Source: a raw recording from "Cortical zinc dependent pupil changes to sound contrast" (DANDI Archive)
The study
The authors play background sounds (dynamic random chords) of equal mean level but low or high contrast, meaning a narrow or wide spread of sound levels, to awake head-fixed mice, while imaging auditory cortex and filming the pupil. They ask whether contrast changes pupil diameter and whether this depends on synaptic zinc, using the chelator ZX1, ACSF vehicle and ZnT3 knockout mice.

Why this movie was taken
It is one baseline trial of many, before any chelator, in a wild-type C57BL/6J female (AA0314, 47 days old). Two-photon imaging of right auditory cortex at 5 frames/s; viral GCaMP6f (CaMKII promoter, mainly excitatory neurons) brightens as calcium rises with firing. Left: fluorescence. Right: dF/F against each pixel's 25th percentile in the clip, -5.7% (black) to +46.5% (white); field-wide mottling there can be the brain shifting in depth. No sound 0-4 s; low contrast (50-60 dB) 4-14 s; high contrast (40-70 dB) 14-24 s; no sound after 24 s. Whole trial, 170 frames, 0-33.8 s, motion-corrected by the authors, smoothed over three frames. Scale not recorded; eye not shown; the picture may be rotated or mirrored. Not chosen for its content, so it may be uneventful.

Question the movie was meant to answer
Does fluorescence in auditory cortex change when sound starts, switches contrast or stops, and if so where and when?

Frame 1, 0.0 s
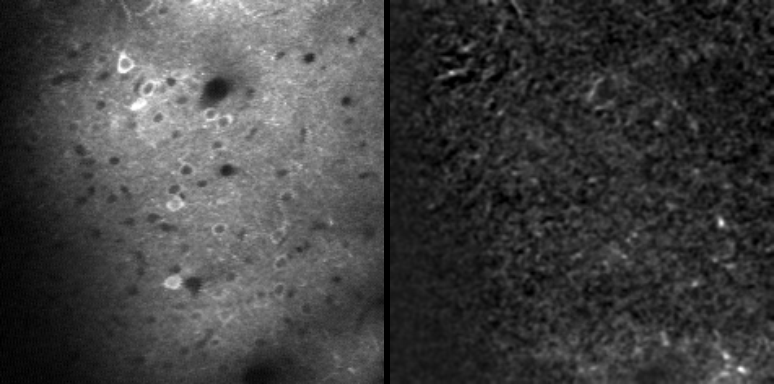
The excitatory neurons of this auditory cortex patch, probably layer 2/3 though the depth is not given, sit in a dense felt of dendrites and axons, the neuropil. GCaMP6f fills cytoplasm but stays out of most nuclei, so labelled cells appear as rings, one with the triangular outline of a pyramidal cell. The many small dark holes are probably unlabelled or weakly expressing cell bodies, and the larger ones blood vessels that carry no indicator. A few cells are bright throughout, which could mean high expression or calcium as easily as firing.

Sound normally reaches these cells through the auditory thalamus. Spikes open calcium channels, and GCaMP6f reports the rise within a fraction of a second and fades over about a second or less. In other work, auditory cortical neurons lower their gain when contrast is high; synaptic zinc, co-released with glutamate by many cortical neurons, can shape such gain. This trial gives the pre-chelator baseline.

The mouse is now in silence and the network is near its resting level: dF/F is low and grainy across the neuropil, with no cell body in the close-up clearly lit. Small spots toward the lower right edge may be spontaneously active processes; the paired streaks at upper left look like slight tissue movement.

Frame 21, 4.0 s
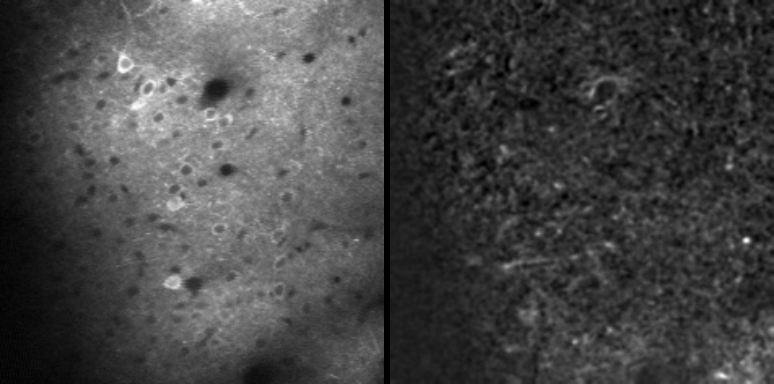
Even in silence, single neurites fire here in brief, scattered episodes while the wider network stays near rest. At 0.6 s several branch segments and spots lit together near the lower edge, then were gone by 1.4 s, about as fast as GCaMP6f fades. Their shared timing and orientations spreading from one area suggest dendrites of one cell, perhaps with its body out of plane, though separate axons could also fire together. A curved branch followed at 3.4 s, and now a long thin process and a bright spot elsewhere, so different processes take turns.

The filled, bright cell below the triangular one dimmed, falling below its own baseline by 3.4 s. Its calcium may have dropped, or it may have slipped slightly in depth; either way its brightness is not fixed. The rim around the large vessel suggests small tissue or vessel-wall movement.

Sound begins only now, so the newly lit process cannot yet be credited to it.

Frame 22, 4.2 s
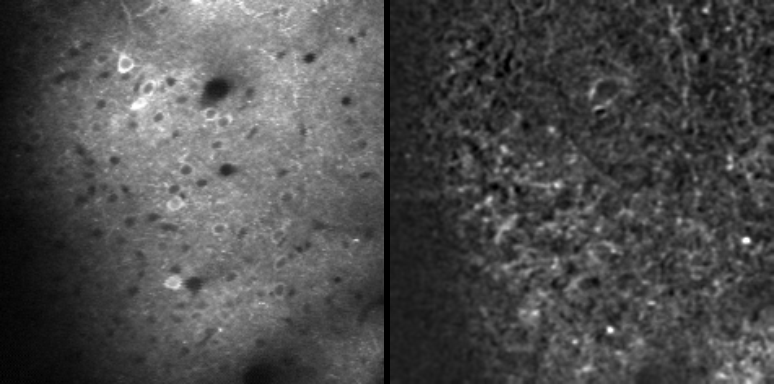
Within 0.2 s of sound onset, dendrites and axons across the patch brighten together, probably because calcium rises in many of them, with a small shift in tissue depth possibly mixed in. The rise begins almost entirely within this one frame. It is strongest in the lower neuropil, where typical fluorescence is already about 7% above its level in silence, against about 5% in the middle and 2-3% near the upper edge. Short neurite segments and spots stand out in the middle, and a long beaded process, probably a dendrite or axon, appears beyond the large vessel.

Hardly any structure loses signal: the gaps beside the bright pieces stay near their earlier level, and the cell rings hold or gain slightly. A change of plane alone should dim structures about as often as it brightens them, unless the new plane is richer in indicator. A thalamic volley could reach cortex well within this time. No cell body clearly lights up, however, and an animal starting to move at sound onset could shift the brain.

The long process seen at 4.0 s is weakening and barely stands out from the brighter neuropil, a decline that GCaMP6f decay after brief firing would allow.

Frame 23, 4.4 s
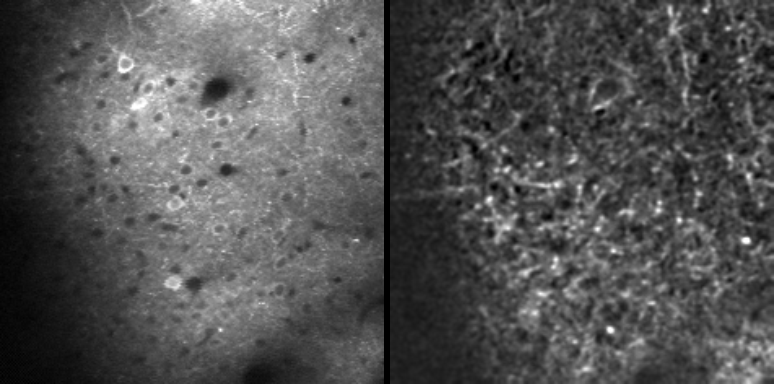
The shared rise nears its peak in the first 0.4 s of low-contrast sound, as calcium probably builds in many dendrites and axons at once. Typical fluorescence now stands about 10% above silence in the lower neuropil, 7% in the middle and 4-5% near the upper edge. The short process with a bright swelling at its end strengthens in place, new spots appear around it, and the beaded process beyond the large vessel becomes clearer, with side branches near its top. A long thin process also emerges across the dim edge of the labelled area.

Persistence at fixed positions argues against frame-to-frame noise, and a rise completed over two or three frames is what GCaMP6f, blurred by the three-frame smoothing, would give if sound-driven input reached the patch. Gaps between the bright segments still do not fall below their earlier level. The texture does change somewhat more than in silence, and fine processes sharpen in the fluorescence, so a depth shift may contribute. No cell body clearly lights up, leaving population spiking unshown. A return to the earlier texture would favour movement; gradual fading without a change of structure would favour calcium.

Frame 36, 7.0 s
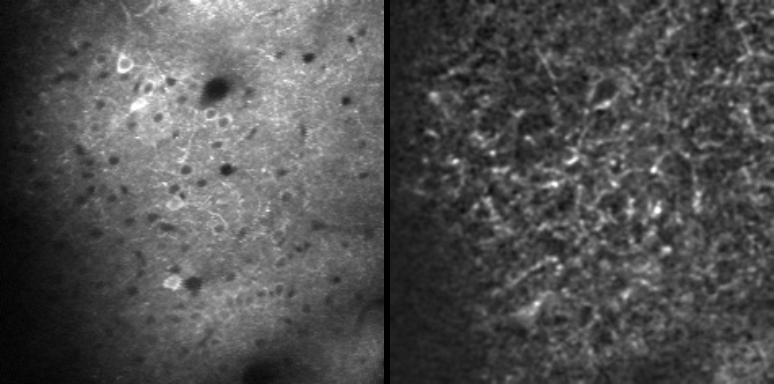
The patch stays bright three seconds into low-contrast sound, so its neurites probably keep receiving raised input that adapts only slowly. Neuropil fluorescence peaked at about 4.8-5.2 s, roughly 11% above silence low in the patch. It eased a little by 5.6 s, when two bright spots there also vanished, but by 7.0 s the lower neuropil keeps about 70% of its rise, the middle about 80%, and the upper part is as bright as at any time so far. A single onset volley would have left GCaMP6f within about a second.

A lasting change of plane is the main alternative. Several short processes in the middle stayed bright in place, while the beaded process beyond the large vessel largely faded. In the fluorescence a curled neurite sharpened beside a ring cell, and a row of dark, probably unlabelled cell bodies, already faintly visible in silence, stands out more; brighter neuropil around them could do that without any movement.

A faint triangular patch with a process, probably a pyramidal cell, appears near the lower bright cell, perhaps only entering focus. No established cell body clearly lights up, so sustained spiking to low contrast is not shown.

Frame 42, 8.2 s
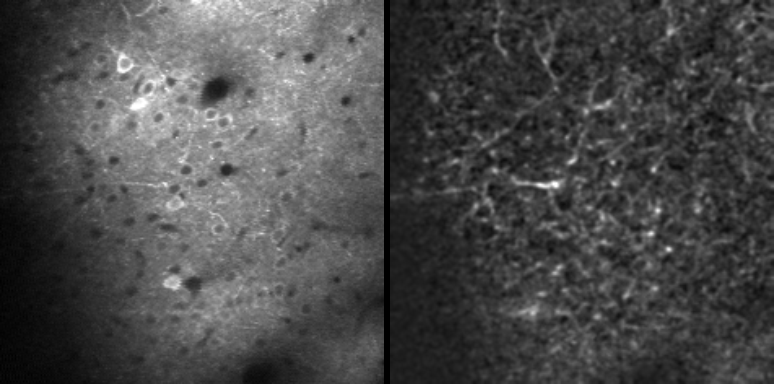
The raised neuropil signal now declines, four seconds into the low-contrast sound, while a few single processes brighten against it. Low in the patch about half of the onset rise is left by 8.2 s, with somewhat more remaining in the middle. This suits input that adapts, though a slow return of the tissue could look similar.

From about 7.6 s the short process with a bright swelling brightened again, and the fluorescence shows the swelling as the tip of a long, thin dendrite or axon crossing the dim edge of the labelled area. This process is not new: it had been lit on and off since about 4.4 s, weakened near 7.2-7.4 s, and peaks again at about 8.0 s. A forked process near the large vessel, present since about 4.6 s, likewise peaks near 7.8 s. Recurrence at fixed sites suits renewed firing at least as well as neurites sliding into focus, and the unlabelled cell bodies keep their contrast from 7.0 to 8.2 s, so no large depth shift is evident. No cell body clearly lights up.

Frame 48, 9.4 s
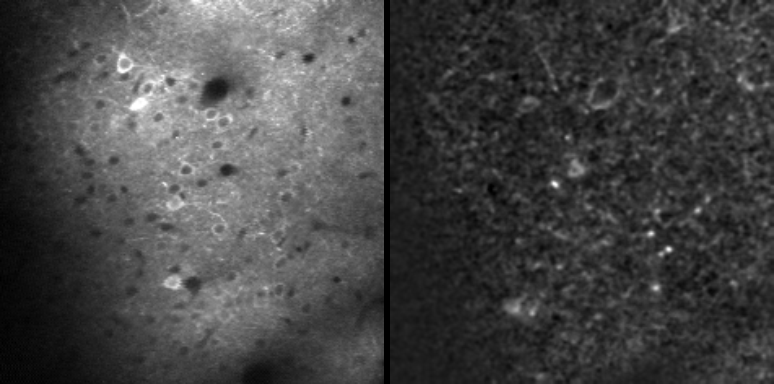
The neuropil is settling toward its level in silence, and against this quieter background a few neurons now look active. The long neurites seen at 8.2 s, including the one crossing the dim edge, faded together within about 0.4 s, leaving only the bright swelling. Falling calcium after shared firing would do this; loss of focus could too, but the unlabelled cell bodies change no more than they do in quiet stretches.

The faint triangular cell near the lower bright cell brightened from 8.8 s, peaked at 9.0 s about 36% above its baseline with short processes showing, and was fading by 9.4 s. That is about the time course of a GCaMP6f transient, although movement through focus remains possible. A branched process at the far edge also came and went around 9.0 s.

By 9.4 s a cell that had looked like a dark hole shows a bright ring around its nucleus, nearly 20% above baseline, another candidate for somatic firing. Sparse activity five seconds into steady low contrast need not be driven by the sound. The neuropil, still about 2% above silence, shows no new collective rise.

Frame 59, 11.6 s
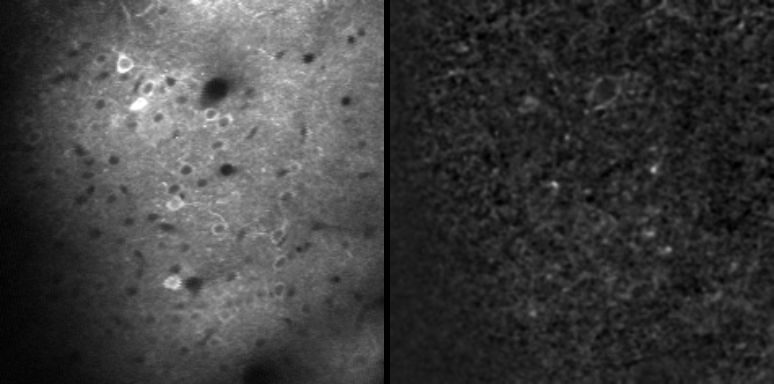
Single neurites again fire in brief, scattered episodes as the network returns to rest, now more than seven seconds into steady low-contrast sound. By 10.2 s a short process ending near the ring cell with the curled neurite lit strongly in both fluorescence and dF/F, as did a spot at the edge of the lower bright cell. Both weakened by 10.4 s and were gone by 10.8 s. An abrupt rise and quick fade, with surrounding cells staying sharp, suits a calcium transient in a dendrite or axon better than depth drift. Their shared timing could reflect common input or chance. A line of elongated spots at the far edge of the patch then flashed at 11.2 s and vanished.

The cell with the bright ring at 9.4 s lost it by 9.8 s, compatible with a small transient but too brief to exclude focus. By 11.6 s the long-lasting swelling has dimmed and the neuropil is back within about 1% of its level in silence. The raised signal that followed sound onset has therefore decayed while low contrast continues, as adaptation would predict, though a slow return of the tissue is not excluded.

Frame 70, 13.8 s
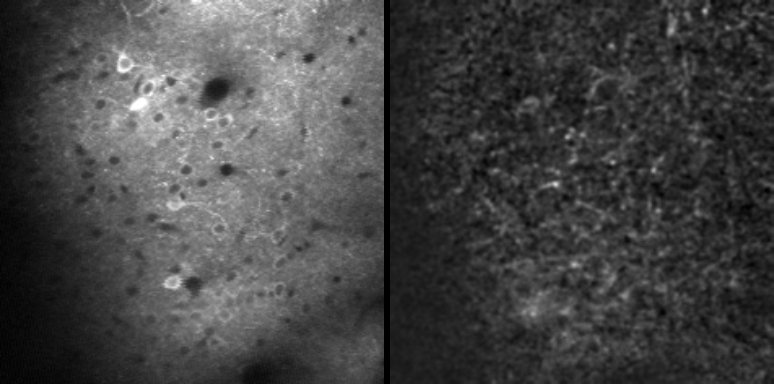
Before the contrast switch, a small group of neurites becomes active just below the lower bright cell, while the network around it stays near rest. By 12.4 s several branches and spots lit together there, beside the faint triangular cell that brightened at 9.0 s and at some of the spots that lit with it. The triangular body itself rose only slightly. Such a local start, repeated at the same site, suits calcium entering the dendrites of one cell, or a few neighbouring processes, better than movement. The glow stayed through 13.4 s, longer than a single brief GCaMP6f transient, so repeated firing is likely. By 13.8 s it had softened into a haze, through decay, loss of focus or both.

From 13.0 to 13.4 s fine neurites brightened across the middle and upper neuropil, and the swelling regained its attached process. This resembles the texture after sound onset, but typical fluorescence rose by only about 1%, so it is a change in a few fine processes, through sparse activity or a slight change of plane. It eased by 13.8 s, as grainy brightness began in the lower neuropil. Because each frame is blended with its neighbours, that last faint rise may belong to the moment of the switch itself.

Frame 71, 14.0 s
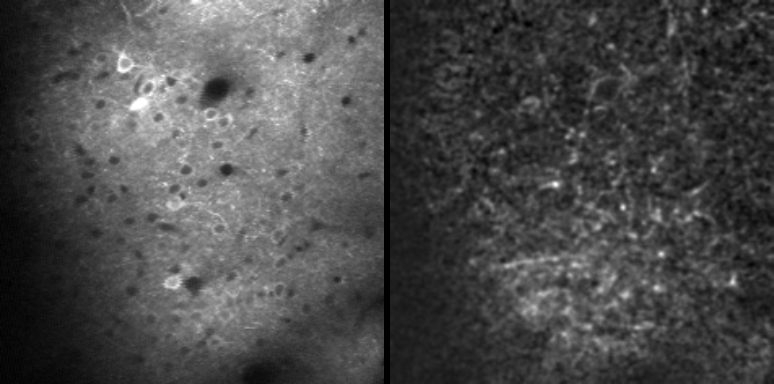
The lower neuropil brightens collectively just as the sound switches to high contrast, as shared input to many dendrites and axons would do. Typical fluorescence there jumps by about 8% from 13.6 s, against less than 3% in the middle and almost nothing near the upper edge. Allowing for the three-frame smoothing, the rise fits a single step in this frame, and most of the faint rise at 13.8 s is what blending would carry back from it. Several separate spots appear, and a long, thin process lights along much of its length: the same process that was lit at 4.0 s, as sound began.

The established cell rings and dark cell bodies look nearly unchanged in the fluorescence, which favours calcium. A process lighting along its length at once also suits a spike or strong input, though a neurite lying flat could enter focus just as suddenly. Louder moments in the wider level range could drive cells whose gain is still set for low contrast, but this is a guess. A local haze and the swelling's attached process were already present before the switch. A faint ring cell near the lower edge begins to brighten, so far no more than the lower neuropil in general.

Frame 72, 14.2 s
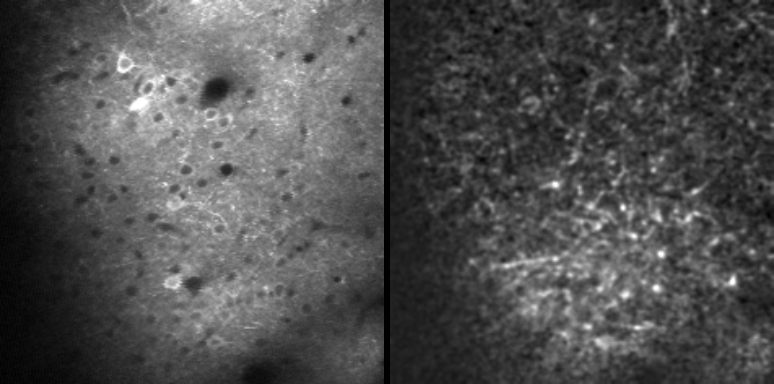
The collective brightening approaches its full size in the first 0.2 s of high contrast, and one cell body now joins it. Across the middle and lower neuropil, spots and short branches already lit at 14.0 s grow brighter in place, new segments join them, and the long, thin process stays lit. Low in the patch typical fluorescence is about 11% above its level at 13.6 s, a rise as large there as the one at sound onset, but it is weaker in the middle and slight near the upper edge. Building at fixed sites is what GCaMP6f would show if the switch had driven shared input.

A small depth shift may be mixed in: a fine beaded process emerges below the large vessel as the glow at the vessel rim fades. The dark cell bodies low in the patch look crisper, but brighter neuropil around them would also do that.

Near the lower edge, a compact patch about 26% above baseline sits on a faint ring cell with a short process. The fluorescence already showed that cell from about 10 s, so it was in the plane before the switch. It has therefore probably begun to fire rather than entered focus. The established bright cells show no matching rise.

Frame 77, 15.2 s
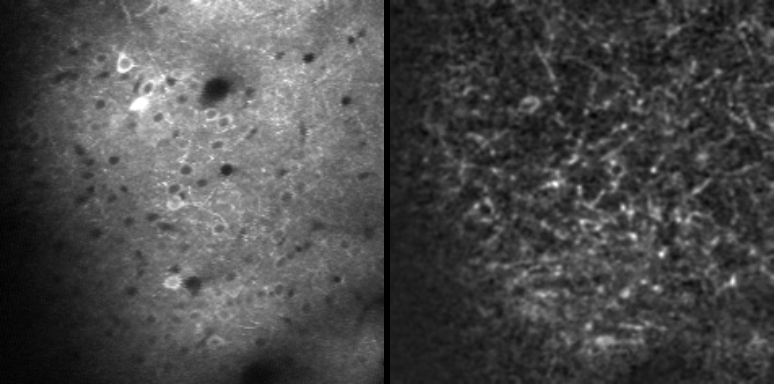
The lower neuropil's collective brightening is transient: it holds for about 0.6 s, then fades between 14.8 and 15.2 s while high contrast continues. The compact patch near the lower edge peaks at 14.4-14.6 s, about 32% above baseline, and eases to about 21%. The long, thin process stays lit to 14.8 s and is nearly gone by 15.2 s. This is about how GCaMP6f would report a brief volley into dendrites and axons that then adapts. It is much shorter than the rise after sound onset, which held most of its size for over three seconds.

Over the same period fine neurites emerge across the middle and upper neuropil, including one beside the large vessel, so a change of plane could contribute. The unlabelled cell bodies change no more than in quiet stretches, however, which makes loss of focus an unlikely cause of the whole fade.

The filled cell below the triangular one shows a clearer rim in dF/F, faintly present at 14.2 s. A rim alone could reflect movement. Apart from the compact patch, no cell body clearly follows the switch, and population spiking remains unshown.

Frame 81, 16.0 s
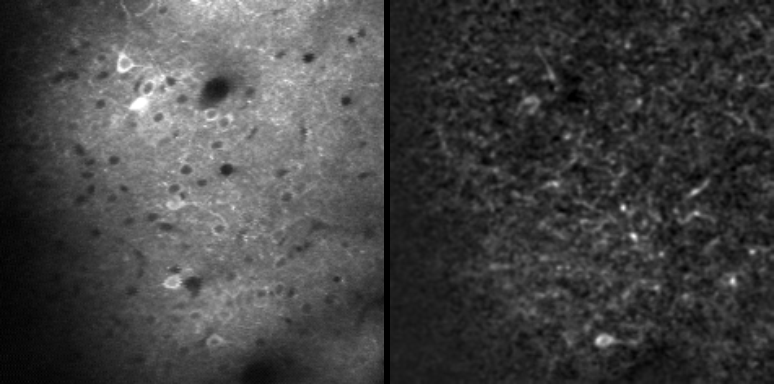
The patch quiets about two seconds into high contrast, leaving one cell near the lower edge as the clearest candidate for somatic activity. The fine neurites across the middle and upper neuropil fade together from 15.4 s. By 16.0 s the grainy lower neuropil has lost about four fifths of the rise that came with the switch. Decaying calcium explains this simply, since the unlabelled cell bodies keep nearly the same outline and contrast.

The compact patch does not follow the neuropil down. It recovers to about 25% above baseline by 15.6 s with a process attached, and by 16.0 s is a ring around a dark nucleus, the shape this cell already had in the fluorescence before the switch. A cell staying bright in an unchanged outline while the neuropil falls suits repeated spiking better than a change of focus. A short oblique process and a few spots brighten by 15.6-15.8 s, so activity elsewhere, if that is the cause, is sparse. Sustained population drive from high contrast is not shown, although this one cell may be responding to it.

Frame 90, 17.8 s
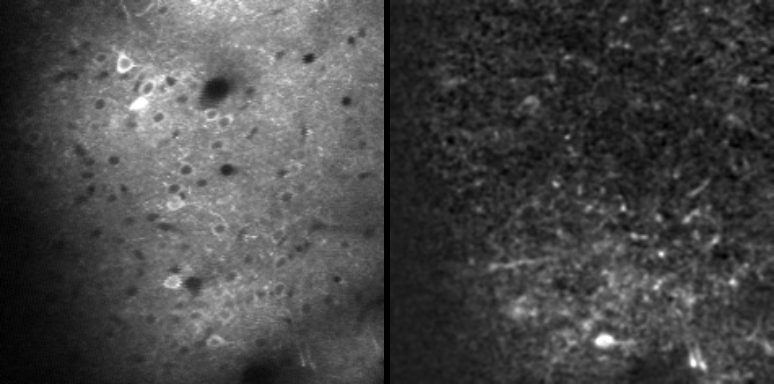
About 3.8 s into steady high contrast, many dendrites and axons in the lower neuropil brighten together again, probably from shared input. The network is quiet from 16.4 to 16.8 s, then grainy dF/F builds through 17.6 and 17.8 s with scattered spots, a hazy cell-sized patch and the same long, thin process that lit at 4.0 and 14.0 s. The rise is about two thirds the size of the one at the switch and builds over about a second instead of in one step; the middle and upper neuropil gain only 1-2%. The contrast switch is therefore not needed to recruit this region and this neurite, though loud chords within the sound could still drive them.

The cell near the lower edge stays lit through the lull at 21-25% above baseline, then brightens to over 40% with the neuropil. Outlasting the quiet in an unchanged outline suits repeated spiking better than a single transient. As the rise builds, two parallel processes appear in the fluorescence near the lower vessel. They stand out alone while the unlabelled cell bodies keep their contrast, so local firing is at least as likely as movement.

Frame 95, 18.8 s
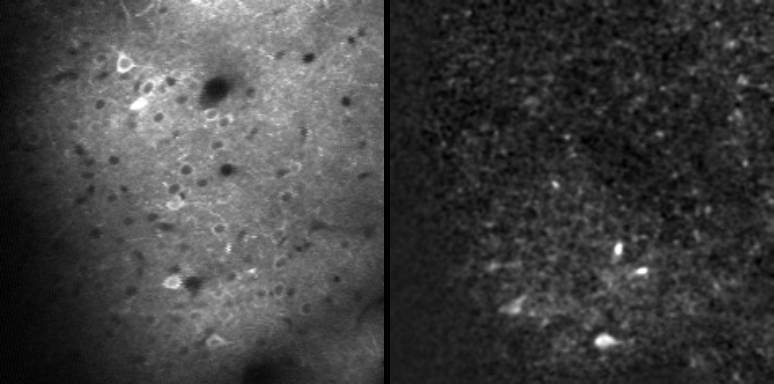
The collective activity in the lower neuropil ends while a few separate structures stay or become bright, so the network probably moves from shared input back to sparse firing during steady high contrast. Grainy dF/F peaks at about 18.0 s and fades through 18.4 s, along with most of the scattered neurites. The two parallel processes near the lower vessel go by 18.6 s too; having lit for under a second, they behave as GCaMP6f would after brief firing, and the unlabelled cell bodies give little sign of a depth shift.

The cell near the lower edge peaks at about 48% above baseline at 18.0 s and still stands at 35% by 18.8 s, strengthening the case for repeated spiking. Two compact neurite segments light from 18.4 s and strengthen together to 18.8 s, perhaps dendrites of one cell or processes sharing input. Another spot flashes at 18.4 s and is gone by 18.8 s. The hazy cell-sized patch resolves by 18.6 s into a triangle with a process, probably a pyramidal cell firing or entering focus. None of this coincides with a contrast switch.

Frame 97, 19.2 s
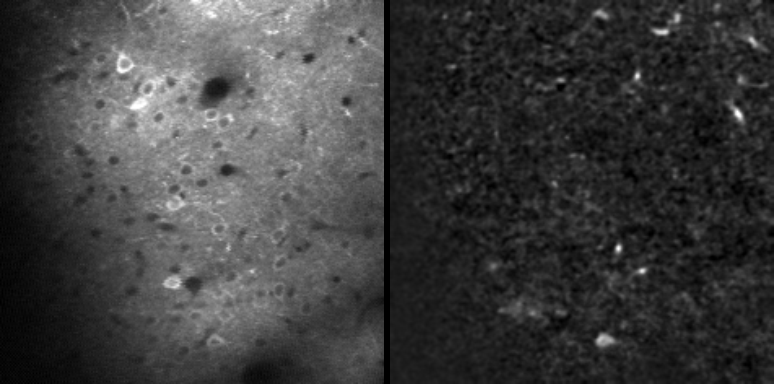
The bright structures low in the patch fade while separate neurites light beyond the large vessel, so activity probably passes from one small group of processes to another. From 19.0 s several short segments appear near the upper far edge and strengthen by 19.2 s, when some are also visible in the fluorescence. Only these segments brighten, and the unlabelled cell bodies keep their contrast over the same 0.4 s, which favours firing over a change of plane. The filled cell below the triangular one dims slightly, and faint alternating streaks appear near it; that is local movement faster than the scan, not calcium.

The two compact segments dim in step, which fits calcium decaying after shared activity. Their faint tails point toward the hazy patch of neuropil between them and the cell near the lower edge, modestly supporting dendrites of one cell. The hazy pyramidal-shaped cell falls to less than half its level at 18.8 s and loses its outline. The cell near the lower edge stays lit but weakens from about 35% to 22% above baseline. The neuropil low in the patch is now at its quietest since sound began, so high contrast shows no sustained population drive.

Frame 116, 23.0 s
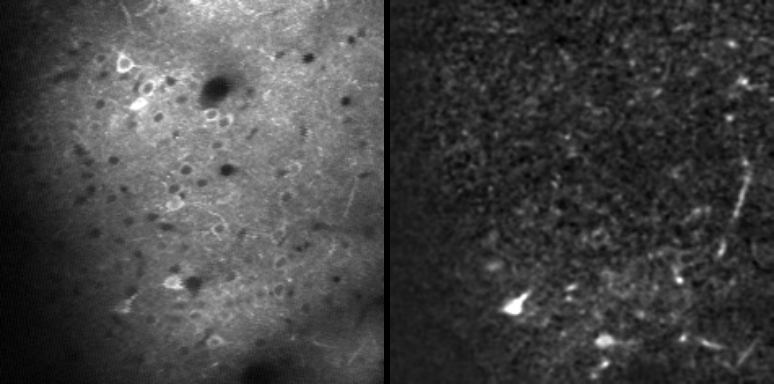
Individual neurons fire convincingly during steady high contrast, while the network as a whole stays sparse. By 19.8 s one of the paired ring cells just below the large vessel brightens in soma and radiating dendrites together, about 36% above baseline. At 20.4 s its body is dimmer and its dendrites are lost, and by 21.2 s it has nearly gone. Its partner barely changes, so this is the best spiking candidate yet: drift should not light one whole arbor selectively.

The segments beyond the vessel disappear at 19.8 s, return together and brighter at 20.2-20.4 s, then vanish by 21.2 s. Repeated firing of one cell's branches is plausible, though a returning plane may contribute. At 20.2 s a small patch with a long straight process also lights beside the filled cell and is gone by 20.6 s.

A lull follows, with faint haze low in the patch, while the cell near the lower edge stays 13-31% above baseline and a pair of spots lights just beyond it from 21.8 s. By 23.0 s the hazy pyramidal cell shines with its process, over 60% above baseline, probably firing. A long process at the far edge lights too. None of this coincides with a contrast switch.

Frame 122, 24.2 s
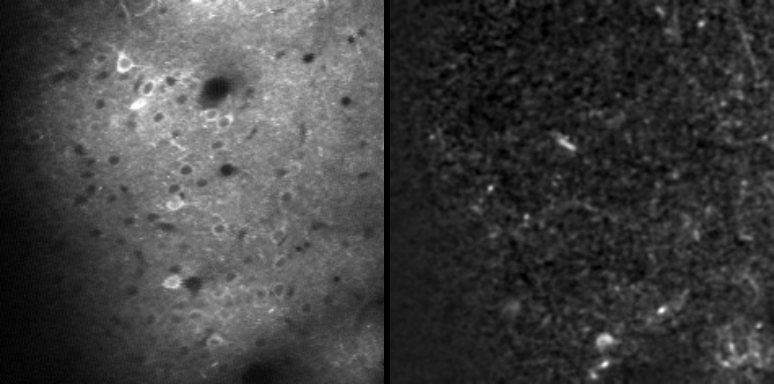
A ring cell fires again in the last second of high contrast, and activity is already falling when the sound stops at 24.0 s. The same member of the pair below the large vessel that fired at 19.8 s brightens from 23.2 s. It peaks at 23.4-23.6 s, about 41% above baseline, with faint fine neurites around it at 23.4 s, and is nearly gone by 24.0 s. Its partner changes little, so a brief burst of spikes suits this better than drift.

The hazy pyramidal cell loses about half its signal every half second and is nearly back to baseline by 24.2 s, as decaying calcium would do; it also blurs and loses its process, so focus may contribute. The long process far from it fades too. The cell near the lower edge peaks at 23.6 s, about 46% above baseline, and is still at 26% by 24.2 s.

A cluster of branches lights in the far lower corner from 23.8 s, before offset. A short mid-patch neurite appears at 24.0 s, but smoothing blurs its timing. In the first 0.2 s of silence, no collective offset response is visible.

